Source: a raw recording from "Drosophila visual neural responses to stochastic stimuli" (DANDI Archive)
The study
The authors image neurons of the fly motion-detection circuit by two-photon microscopy during visual stimulation. They alter ion channel expression in single cell types to ask how input timing relates to the speed tuning of motion detection.

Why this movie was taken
It is one of many recordings, from control and manipulated flies, made to measure the responses of individual cell types; it was not chosen for what it shows. It films the optic lobe of a living female fly with RNAi against the glutamate-gated chloride channel GluCl in Mi1, a neuron that excites the T4 motion detectors. Mi1 expresses GCaMP6f, which brightens as calcium rises (excitation 930 nm). One grey fluorescence panel; 195 frames, 0 to 59.69 s, each averaging 4 raw frames (363-1142 of 11576; timing assumes 13 Hz), so fast changes are blurred. Smoothed by 1 px, fixed contrast, gamma 0.9, enlarged 2x; scale not recorded; may be rotated or mirrored. The stimulus shown during the clip and its times are not stored; stripes or uniform flicker are probably stray stimulus light. Stored frames appear already motion-corrected: black margins and jumps can remain, and 9 raw frames were moved back. Bleaching is not corrected.

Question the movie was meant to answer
How does calcium in Mi1 neurons vary over time during visual stimulation when GluCl is knocked down?

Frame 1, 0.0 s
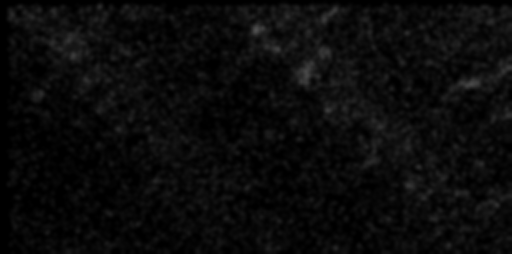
Mi1 neurons repeat once per column across the fly's medulla, each with a cell body outside the neuropil and a neurite with arbors in layers M1, M5 and M9-10. From other work, the lamina neuron L1 releases glutamate onto Mi1 in the dark, and GluCl lets chloride in and holds Mi1 down. When light brightens, L1 hyperpolarizes, glutamate release falls, and Mi1 is released from inhibition, depolarizes and takes up calcium. Its acetylcholine then excites T4 dendrites in M10, so the timing of Mi1 shapes T4's speed tuning. Here RNAi should reduce GluCl in Mi1, probably only partly. The experiment asks how Mi1 calcium then follows the stimulus; other receptors or circuit inputs might preserve the light response, since work elsewhere suggests GluCl is not its only source.

At this moment most Mi1 processes report little calcium. GCaMP6f stands out from the noise only in a few patches, including a clump with a small rounded neighbour and an elongated streak, probably pieces of arbors and neurites crossing the plane. Their brightness could reflect calcium, denser membrane or more indicator, and one frame cannot separate these. Layers cannot be assigned with confidence, so this is a provisional, low-signal starting point, not proven rest.

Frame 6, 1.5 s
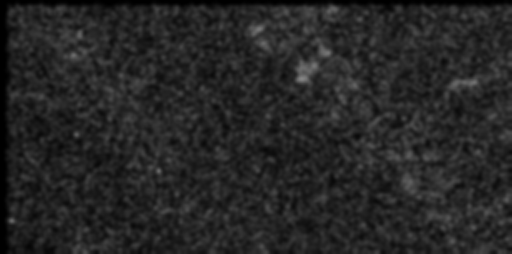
Mi1 neurons have just fired off a calcium transient together: GCaMP6f rises at 0.3 s, peaks near 0.6 s, stays high at 0.9 s and is almost back to its starting level by 1.5 s. The same clump, rounded neighbour and streak brighten and fade in place, so calcium, not just indicator density, drives their signal. Two parallel bands of arbors light up in step, with thin neurites running between and beyond them, as expected for medulla layers, perhaps M5 and M9-10. The largest clump clips at the peak, hiding its true size.

Such synchrony suggests a shared input, probably a brightening that silences L1, so a calcium response persists despite the GluCl RNAi. The diffuse background, perhaps stray stimulus light, is still raised at 1.5 s; if so, Mi1 calcium fell while light stayed on, a transient response. Calcium clearance and GCaMP6f unbinding also shape this decay, and without a control, altered timing cannot be judged.

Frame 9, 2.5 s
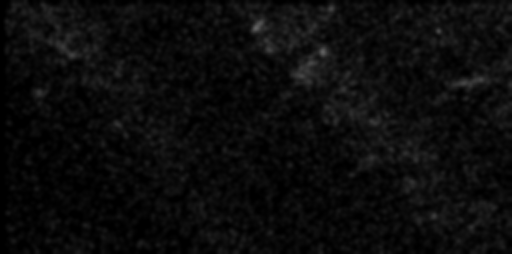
Mi1 neurons stay at low calcium through this second, with no second transient. The clump, its rounded neighbour and the streak hold a weak GCaMP6f signal from 1.5 to 2.2 s while the diffuse background remains raised. If that background is stimulus light, this supports the earlier reading that the response was transient and did not last as long as the light.

By 2.5 s the background drops everywhere at once, including where no Mi1 processes are visible, so it probably marks the light dimming rather than Mi1 losing calcium. The two faint arbor bands stand out better mainly because the haze is gone, and no clear calcium rise accompanies it. That fits an ON cell: in the dark, L1 should depolarize and release glutamate onto Mi1 again. Knockdown should weaken the resulting GluCl inhibition, but with calcium already so low, neither a normal nor a reduced dip could be resolved here.

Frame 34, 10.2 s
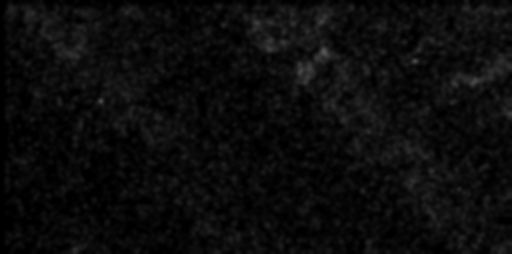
Mi1 neurons remain near their low calcium level, with no second shared transient at any moment between 2.5 and 10.2 s. The clump and its rounded neighbour keep a weak GCaMP6f signal, and both arbor bands stay faint. A curved neurite beside a small arbor near the clump is clearest at 7.7 s, when that arbor and parts of both bands also brighten slightly, and it fades by 10.2 s. The streak drifts up only a little, and just as high at 9.5 s as at 7.7 s. Because the streak also changes length and outlines sharpen more than they brighten, a small focus shift is as likely as a modest calcium rise.

The diffuse background stays low, so the stimulus is probably dim here. If so, reducing GluCl has not left Mi1 at obviously high calcium in the dark: remaining GluCl, other inhibition or simply little excitatory drive could keep it low. Membrane voltage could still be altered, since GCaMP6f reports small depolarizations below the calcium threshold poorly.

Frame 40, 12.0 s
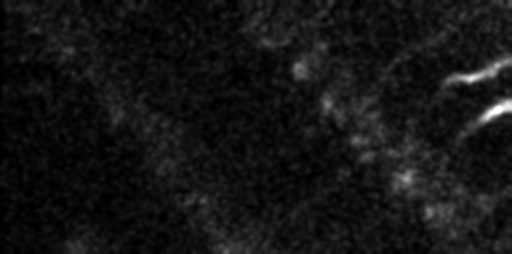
Mi1 neurons at the end of the array away from the clump are raising calcium, so this is a local response, unlike the first shared transient. A second curved neurite beside the streak, faint at 10.5 s, climbs from 11.4 s and is more than five times brighter by 12.0 s, while the streak about doubles. Arbor patches in the nearer band on the same side rise two- to threefold. The farther band also rises about threefold at its matching end, from a very faint start, while its opposite end does not change. The clump and its rounded neighbour hardly rise.

A rise limited to neighbouring columns and shared by both arbor levels is what calcium entering whole Mi1 cells would produce, probably under a local stimulus. The tissue shifts slightly and some outlines change, but a focus shift alone should not build steadily over several tenths of a second in matching stretches of both bands while leaving the clump dim.

The diffuse background in clear tissue stays low, so no general brightening accompanies it, and nothing here isolates an effect of weakened GluCl inhibition.

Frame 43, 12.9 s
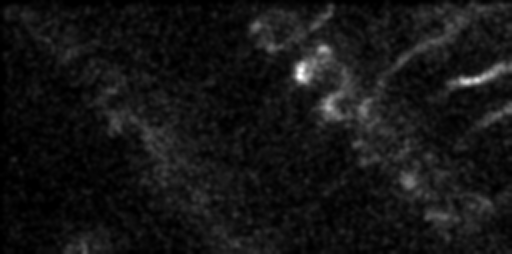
Mi1 calcium is travelling across the columns toward the clump, which explains why processes brighten and fade out of step. The second curved neurite and the arbors farthest from the clump peak at 12.3 s. The hooked arbor surges at 12.3 s and is highest at 12.6 s with the streak and a newly visible third neurite that joins it, showing one Mi1 branch meeting its arbor, probably within one column. By 12.9 s the second neurite keeps only about a quarter of its rise, while the clump is still climbing and has about tripled since 12.0 s.

The farther band follows the same order: its end away from the clump peaks at 12.3 s and is fading by 12.9 s, while its middle stays raised. Ordered rise and fall at both arbor levels favours calcium over tissue shifting in depth, although small shifts probably explain some changes of outline. A bright feature crossing successive columns would produce this.

The diffuse background stays low, which does not exclude a narrow stimulus. No effect of GluCl loss can be read from the order alone.

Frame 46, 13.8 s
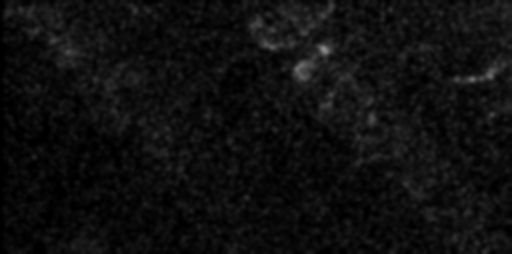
Mi1 neurons finish the passing transient at the clump, then return to low calcium. At 13.2 s the clump and its rounded neighbour reach their peak, while the second curved neurite and the arbors away from the clump are already near baseline and the hooked arbor has fallen to about a third of its rise. The clump and neighbour then lose most of their GCaMP6f signal by 13.8 s. The small arbor beyond them brightens only slightly, so the activity largely stops there.

The farther band agrees: its middle is highest at 13.2 s, after the end away from the clump has faded. The activity therefore takes about a second to move across these columns, and each process fades in place at a speed GCaMP6f allows. The clump thins to a ring by 13.8 s and faint arcs remain where the hooked arbor was, so a slight shift in depth may add to the dimming.

The diffuse background stays low throughout. Mi1 with reduced GluCl can evidently return to low signal within about a second, but whether calcium clears more slowly than normal cannot be judged here.

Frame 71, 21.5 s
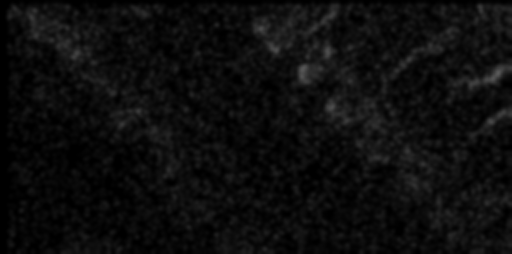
Mi1 neurons stay at low calcium after the passing transient, with no further transient between 14.2 and 21.5 s. The clump and its rounded neighbour are dimmer by 15.1 s and stay weak, while the streak persists. The second curved neurite returns at 16.3 s, nearly vanishes by 19.1 s and returns again.

From 19.4 s the hooked arbor stays modestly brighter, and at 20.3 s several arbors in the nearer band sharpen into adjoining open rings, with the streak and neurites clearing too. These rings probably mark neighbouring columns, each Mi1 arbor branching around processes of other neurons. By 21.5 s the rings blur, but a thin neurite leading toward the band, perhaps the third one, remains clear. Because outlines change more than brightness, and the view shifts slightly, tissue movement explains this better than calcium, though a small rise is possible.

The diffuse background stays low, so probable darkness again leaves GluCl-reduced Mi1 without obvious sustained calcium elevation.

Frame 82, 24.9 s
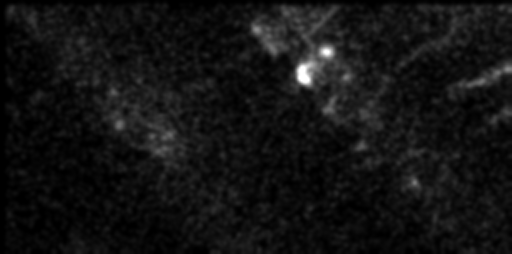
A subset of Mi1 neurons, those around the clump, raises calcium after about three more seconds of low signal. Through 24.0 s the clump and its rounded neighbour only flicker, and the second curved neurite comes and goes. The clump and neighbour start to climb at 24.3 s, about double by 24.6 s and surge in place by 24.9 s, the clump to clipping. The small arbor beside them also rises, and so does one stretch of the farther band, about fourfold, while the rest of that band changes little.

A rise at two depths, starting in the same few tenths of a second, is what calcium entering both arbor levels of the same Mi1 cells would produce, though these arbors cannot be traced to shared cells. The second neurite does not rise and the streak rises only slightly, so their columns are probably not yet responding. A focus shift explains so large a surge in place less well.

No background rise marks a general brightening. A local stimulus could recruit only some columns, but the response cannot be tied to light or to GluCl loss.

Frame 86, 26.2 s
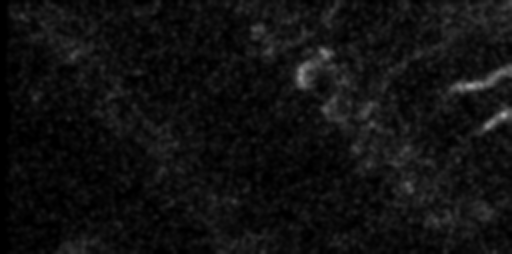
Mi1 neurons carry a calcium transient that passes from the clump outward along the array. The clump, its rounded neighbour and patches of the farther band are strongest around 25.2 s. At 25.5 s the hooked arbor and its third neurite light up, and GCaMP6f spreads along both bands away from the clump. The streak and second curved neurite peak at 25.8 s, as the clump falls; by 26.2 s all have dimmed, the second neurite least.

The activity takes nearly a second to cross, about as long as at 12-13.5 s but in the reverse direction. Both arbor bands follow the same order, so this is a delay between columns rather than between the arbors and neurites of one cell: the hooked arbor and its own neurite rise nearly together. A narrow bright bar or edge crossing successive columns, in opposite directions on the two occasions, could explain both without a clear background rise.

If so, GluCl-knockdown Mi1 still responds locally, with calcium in the clump falling within about a second.

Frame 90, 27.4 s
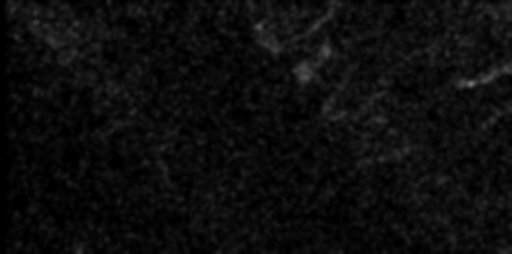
Mi1 neurons complete the passing transient and return to low calcium, with the last-activated processes falling last. The streak and second curved neurite lose much of their GCaMP6f signal between 26.2 and 26.5 s. The second neurite then sinks close to the noise by 27.1 s, while the streak levels off at the weak signal it held before. Both arbor bands fade over the same period, and the clump shrinks from a bright crescent to a dim patch.

The neurites dim mostly in place, so calcium clearance probably dominates. But the steepest drop takes only about 0.3 s, near the limit of GCaMP6f's own decay, so a small focus shift may sharpen it. Focus probably also explains the thin neurite that becomes clearer beside a small arbor near the clump by 27.4 s, since no wider rise accompanies it.

Reduced GluCl therefore does not leave calcium lingering for seconds after this response, although a modest slowing would need control flies to detect.

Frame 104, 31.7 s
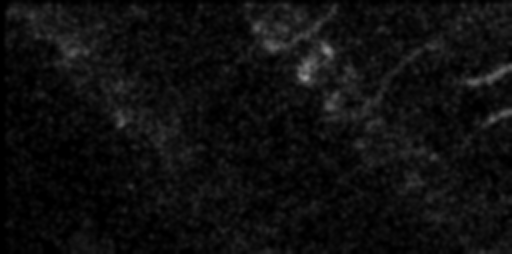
Mi1 neurons stay at low calcium for about four more seconds, then those around the clump begin to brighten. Until 31.1 s the clump and its rounded neighbour hold a weak GCaMP6f signal, and the second curved neurite comes and goes. From 31.4 s the clump and neighbour climb in place, nearly doubling by 31.7 s, with smaller rises in the hooked arbor next to them and a stretch of the farther band. The streak barely changes, and the second neurite rises only slightly.

The long thin neurite running toward the nearer band, probably the third one, sharpens at the same moment. Much the same neurites and a farther-band patch also cleared briefly at 29.5 s without a rise in the clump, so the tissue has probably drifted back to a similar depth. But the clump and neighbour brighten over two successive moments at both arbor levels, so calcium is probably rising too. Starting at the clump resembles 24.3 s more than 12 s, though the rise is still too small to establish an order.

The diffuse background stays low, so no general brightening is evident, and nothing here isolates an effect of GluCl loss.

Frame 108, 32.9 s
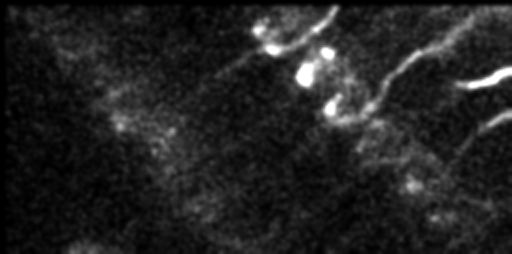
Many Mi1 neurons now produce a strong calcium transient nearly together, so the modest rise at 31.7 s was probably its start. GCaMP6f jumps at 32.0 s in the streak, the second and third neurites, the hooked arbor and the clump. By 32.3 s both arbor bands join, and several bright processes clip. Thin processes continue from the nearer band toward the farther one, as expected of Mi1 axons linking arbor levels within columns.

The two ends of the nearer band come last: the small arbor beyond the clump with its feeding neurite, and the arbors farthest from the clump, are strongest only at 32.6 s, when the second neurite is already falling. This is therefore not a simple sweep toward the clump; activity seems to begin in the middle columns and reach both ends about a third of a second later. Most processes brighten in place, so calcium dominates over focus shift.

A wide, fast or growing bright feature could be the cause. The slight haze is strongest beside the active processes and weak in clear tissue, unlike the even background of the first response, so it is mostly out-of-focus Mi1 fluorescence. Strong responses clearly persist under GluCl RNAi; their timing still needs a control.

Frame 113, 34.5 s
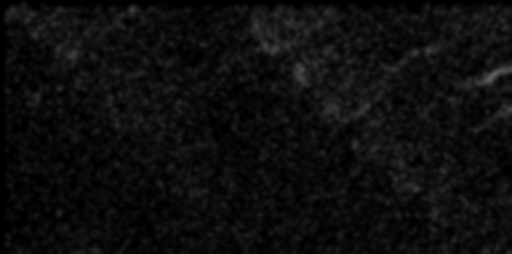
Mi1 neurons clear the large calcium transient within about 1.5 s, and the middle columns recover before both ends of the nearer band. GCaMP6f falls first in the second neurite, then in the streak, third neurite and hooked arbor. The clump and its rounded neighbour are still bright at 33.2 s but collapse by 33.5 s. The small arbor and its feeding neurite stay strong until then, and so do the arbors at the opposite end, which keep about three quarters of their rise at 33.5 s. Both ends sink close to the noise by 34.2 s.

This order matches the rise, when the middle also led, so it does not fit one bright feature moving only toward the clump; a feature that grew outward, or two features, would fit better. In the farther band, one of the longest-lasting patches lies roughly in line with the axon leaving the small arbor, as expected if both arbor levels of one Mi1 cell share a signal, though the axon cannot be followed all the way. Most processes dim in place, so calcium clearance dominates.

The haze between the bands fades with the neurons, as out-of-focus Mi1 fluorescence should. Even this strong response leaves no obvious lingering calcium under GluCl RNAi, but subtle slowing remains untestable here.

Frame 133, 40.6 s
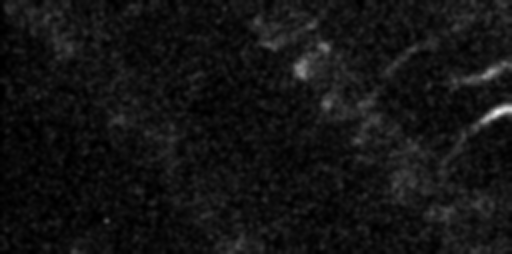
Mi1 neurons spend about four more seconds at low calcium, then brighten slightly and briefly before a local rise begins. Through 38.5 s the clump, both arbor bands and the second curved neurite only flicker near their weak levels. By 39.7 s the clump and its rounded neighbour have about doubled and the streak and second neurite are brighter too, but most of this is lost by 40.0 s. Since the farther band barely follows, it may be a weak response or a focus shift.

From 40.3 s the second neurite climbs again and about doubles by 40.6 s, while the streak changes little. Its thin continuation now reaches toward the nearer band, where arbors at the end away from the clump show a faint rise, as does the farther band on that side. The second neurite brightens along its course, so calcium is probably rising, although a focus shift may be exposing more of its length. It also led at 12 s, so this may be the start of another sweep toward the clump.

No clear background rise marks a light change, and any effect of GluCl loss remains unresolved.

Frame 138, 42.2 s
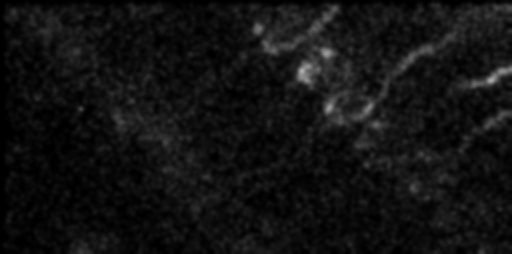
Mi1 neurons produce another strong calcium transient, and its order supports the sweep toward the clump's side suspected at 40.6 s. GCaMP6f in the second neurite, already raised, climbs further by 40.9 s, when the streak, hooked arbor, clump and both arbor bands rise almost together. The third neurite peaks at 41.2 s, and the small arbor beyond the clump at 41.5 s. The decay is more clearly ordered: the second neurite and the arbors away from the clump have largely faded by 41.8 s, while the clump and hooked arbor hold until a general fall at 42.2 s. A bright feature crossing successive columns is the likely cause.

At 40.9 s the hooked arbor has covered more of its rise than the third neurite joining it, as expected if calcium enters first near synapses on the arbor. An axon appears from the small arbor toward the farther band, linking the two levels. Outlines stay largely in place, so calcium dominates over movement. With GluCl reduced, Mi1 still responds, but at 42.2 s the clump keeps nearly 40 percent of its rise, so recovery is not yet complete. A control is needed to judge timing.

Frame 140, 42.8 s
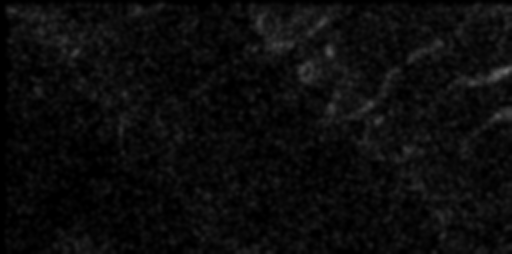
Mi1 neurons finish clearing the calcium transient, and the last-active processes near the clump drop most. GCaMP6f falls by 42.5 s in the clump, hooked arbor, third neurite and small arbor with its feeding neurite, then further by 42.8 s. The farther band sinks close to the noise, as expected if both arbor levels empty together. The whole array therefore takes nearly 2 s from the 40.9 s rise to recover.

The streak and second curved neurite, which responded earlier, change less, and the streak is again among the brightest processes. Their remaining signal probably reflects baseline calcium and abundant indicator in a thick neurite, more than a continuing response. Most processes dim in place, so calcium clearance dominates. But the clump thins to a ring, the third neurite breaks into segments and a short new process appears in the farther band, so a small focus shift contributes. Whether GluCl loss slows this decay remains unresolved.

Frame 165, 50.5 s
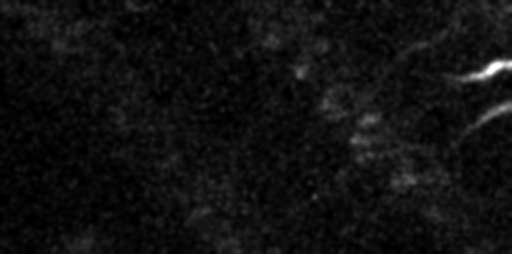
Mi1 neurons spend about 6.5 s at low calcium, then those farthest from the clump respond first, probably starting another sweep. Through 49.2 s the streak and second curved neurite hold weak GCaMP6f signals. A modest brightening of the clump, some arbors and the second neurite at 48.0 s is gone by 48.3 s, so it may be only a focus shift. From 49.5 s the streak begins a slow, uneven rise, joined briefly by a slight rise of the clump that has gone by 50.2 s. By 50.5 s part of the streak has brightened to clipping and the second neurite is clearly brighter, both in place, which favours calcium entry over movement.

Arbors in the nearer band on the same side rise modestly, as do faint farther-band patches, while the third neurite stays faint and the clump is at baseline. That resembles the starts at 12 and 40.6 s, as a bright feature entering these columns would produce, though the streak now leads instead of the second neurite. Neurites outshine arbors probably because they are thick and densely filled with indicator. Reduced GluCl still leaves responses local, with no obvious decline across repeats.

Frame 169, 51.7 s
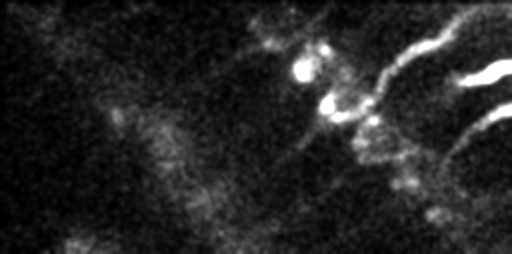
Mi1 neurons build the response begun at 50.5 s into a strong calcium transient that advances toward the clump's side. With the streak and second curved neurite already bright, the hooked arbor and third neurite emerge at 50.8 s. The hooked arbor clips by 51.1 s, the clump is strong by 51.4 s, and the small arbor beyond it rises only modestly by 51.7 s. A bright feature crossing successive columns remains the likely cause.

The hooked arbor saturates before its own neurite becomes uniformly bright, supporting calcium entry near arbor synapses with a lag along the thicker process. Missing margins hide part of that neurite and the clump at 51.1-51.4 s, so their exact delays are uncertain. An axon leaves the hooked arbor toward the farther band, which rises more weakly, as expected if Mi1 carries the response to deeper layers.

The early-responding neurites have not clearly decayed, so activity overlaps across columns. Large responses persist under GluCl RNAi, but their kinetics still need controls.

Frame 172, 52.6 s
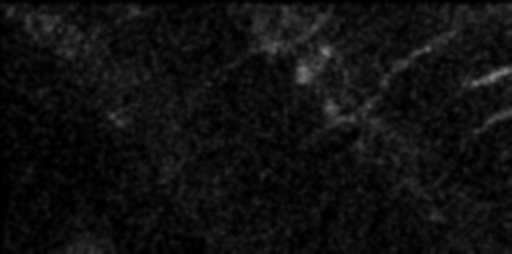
Mi1 neurons clear most of this calcium transient in under a second, again ending toward the clump's side. By 52.0 s GCaMP6f has fallen in the farther band, the second curved neurite and the arbors away from the clump, while the clump and its neighbour still clip. At 52.3 s the clump and neighbour keep nearly half of their rise, more than any other process, and by 52.6 s they are dim. The small arbor beyond the clump rises only weakly and is nearly back to baseline by 52.3 s, so the activity largely ends at the clump. A bright feature leaving successive columns fits this best.

The streak rose first yet still clips at 52.0 s, so it responds for longer than its position in the sweep would predict; slower calcium clearance in a thick process could explain this, though clipping hides when it began to fall. The third neurite remains continuous at 52.3 s, but it and its hooked arbor have fallen to similar fractions of their peaks, so no difference in clearance is evident between them. By 52.6 s the third neurite is thin and broken and the outlines have shifted slightly, so a focus change may steepen the decay. GluCl RNAi again leaves no obvious lingering calcium, but modest slowing remains untestable.

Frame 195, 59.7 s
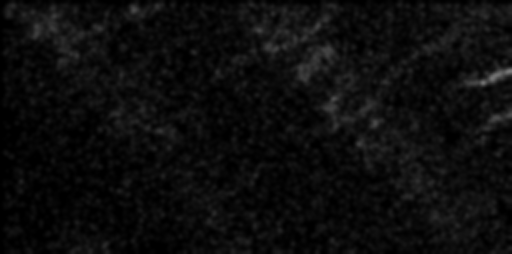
Mi1 neurons finish clearing calcium by 52.9 s, then stay low for nearly seven seconds to the end of the clip. GCaMP6f falls further in the clump, its rounded neighbour, the hooked arbor and the third neurite between 52.6 and 52.9 s. Afterwards both arbor bands stay faint, and the streak is usually the brightest process, as its baseline signal would predict.

The clump looks fuller at 58.5 s and is still broad at 59.7 s, but its change in shape and the lack of a matching rise in the farther band favour a small focus shift over a new response. Without a background rise, no light change is evident.

Across the minute, GluCl-knockdown Mi1 cells produce separate calcium transients, several sweeping across neighbouring columns, and return to low signal within seconds. Partial knockdown or other inputs could preserve these responses: in earlier work, RNAi against GluCl in Mi1 alone did not significantly change its responses to full-field flashes (PMC6845231). Whether GluCl loss alters the responses seen here needs stimulus records and control flies.

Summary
Mi1 neurons repeat once per medulla column and relay brightening to T4. From other work, L1 glutamate inhibits Mi1 partly through GluCl, and light lifts that inhibition. Here GCaMP6f reports Mi1 calcium with GluCl knocked down, probably incompletely.

Calcium was low most of the time, interrupted by six clear episodes. The first was nearly synchronous, peaking near 0.6 s and almost over by 1.5 s. Later ones ran at about 11.4-13.8, 24.3-26.8, 31.4-34.2, 40.3-42.8 and 49.5-52.9 s. Activity at 12 s swept from the second neurite and far arbors to the clump in about a second; at 41 and 51 s it took the same direction, shown at 41 s mainly by the order of decay. At 24.3 s it ran the opposite way at a similar speed. At 32 s most columns rose nearly together, the middle slightly ahead of both ends, which also decayed last. Bright features crossing or growing over successive columns are the likely cause. Both arbor bands usually took part, and in the sweeps they followed the same order, as expected if calcium rises at two levels of each Mi1 cell. Tissue movement altered some outlines, but the large rises and falls occurred mostly in place.

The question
The movie answers this partly. GluCl-knockdown Mi1 calcium varies as discrete transients over a low baseline, lasting about 1-3 s across the array, without obvious decline over the minute. Arbors and neurites are near the noise at 0.0, 27.4 and 59.7 s, apart from the persistently visible streak. They are active at 12.9 s, and at 42.2 s they are partway through decay; 0.6, 25.2, 32.3 and 51.4 s lie near peaks.

Reduced GluCl therefore neither abolishes these responses nor leaves calcium high for many seconds. Earlier work agrees: Mi1-specific GluCl RNAi did not significantly change responses to full-field flashes (PMC6845231). In another recording from this fly, Mi1 calcium repeatedly stays raised for about 5 s, so the brevity here probably reflects the stimulus as well as the cells. The movie cannot show whether knockdown changes response size, delay or decay: stimulus times are missing, the control recordings cannot be matched to the same stimulus, the brightest processes clip, and averaging blurs fast kinetics.

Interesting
1. Activity crosses columns in opposite directions in different episodes, taking about a second at 12 s and at 25 s. This could be retinotopic tracking of moving bars or edges rather than activity spreading between Mi1 cells. I am confident of the order in these two, less of its cause. Aligning per-column traces with stimulus records, and repeating in darkness, would test it.

2. The hooked arbor brightens ahead of its own neurite at 40.9-41.2 s and near 51 s, but not clearly at 25 or 32 s, and the two fall to similar fractions of peak by 52.3 s. Calcium may enter first near synapses, yet the lag is inconsistent. Confidence is low, because clipping, missing margins and focus shifts interfere. Faster volumetric imaging with a calcium-insensitive marker would help.

3. In the first response, calcium falls by 1.5 s while the diffuse background stays raised until about 2.2 s. If that background is stimulus light, Mi1 responds transiently to sustained brightness even with GluCl reduced. In earlier work, Mi1 with GluCl intact also peaked after light came on and settled to a plateau within 2 s (PMC6845231); no clear plateau stands out here. Confidence is low, from one event. Light steps of varied duration, with voltage imaging in control and knockdown flies, would test it.

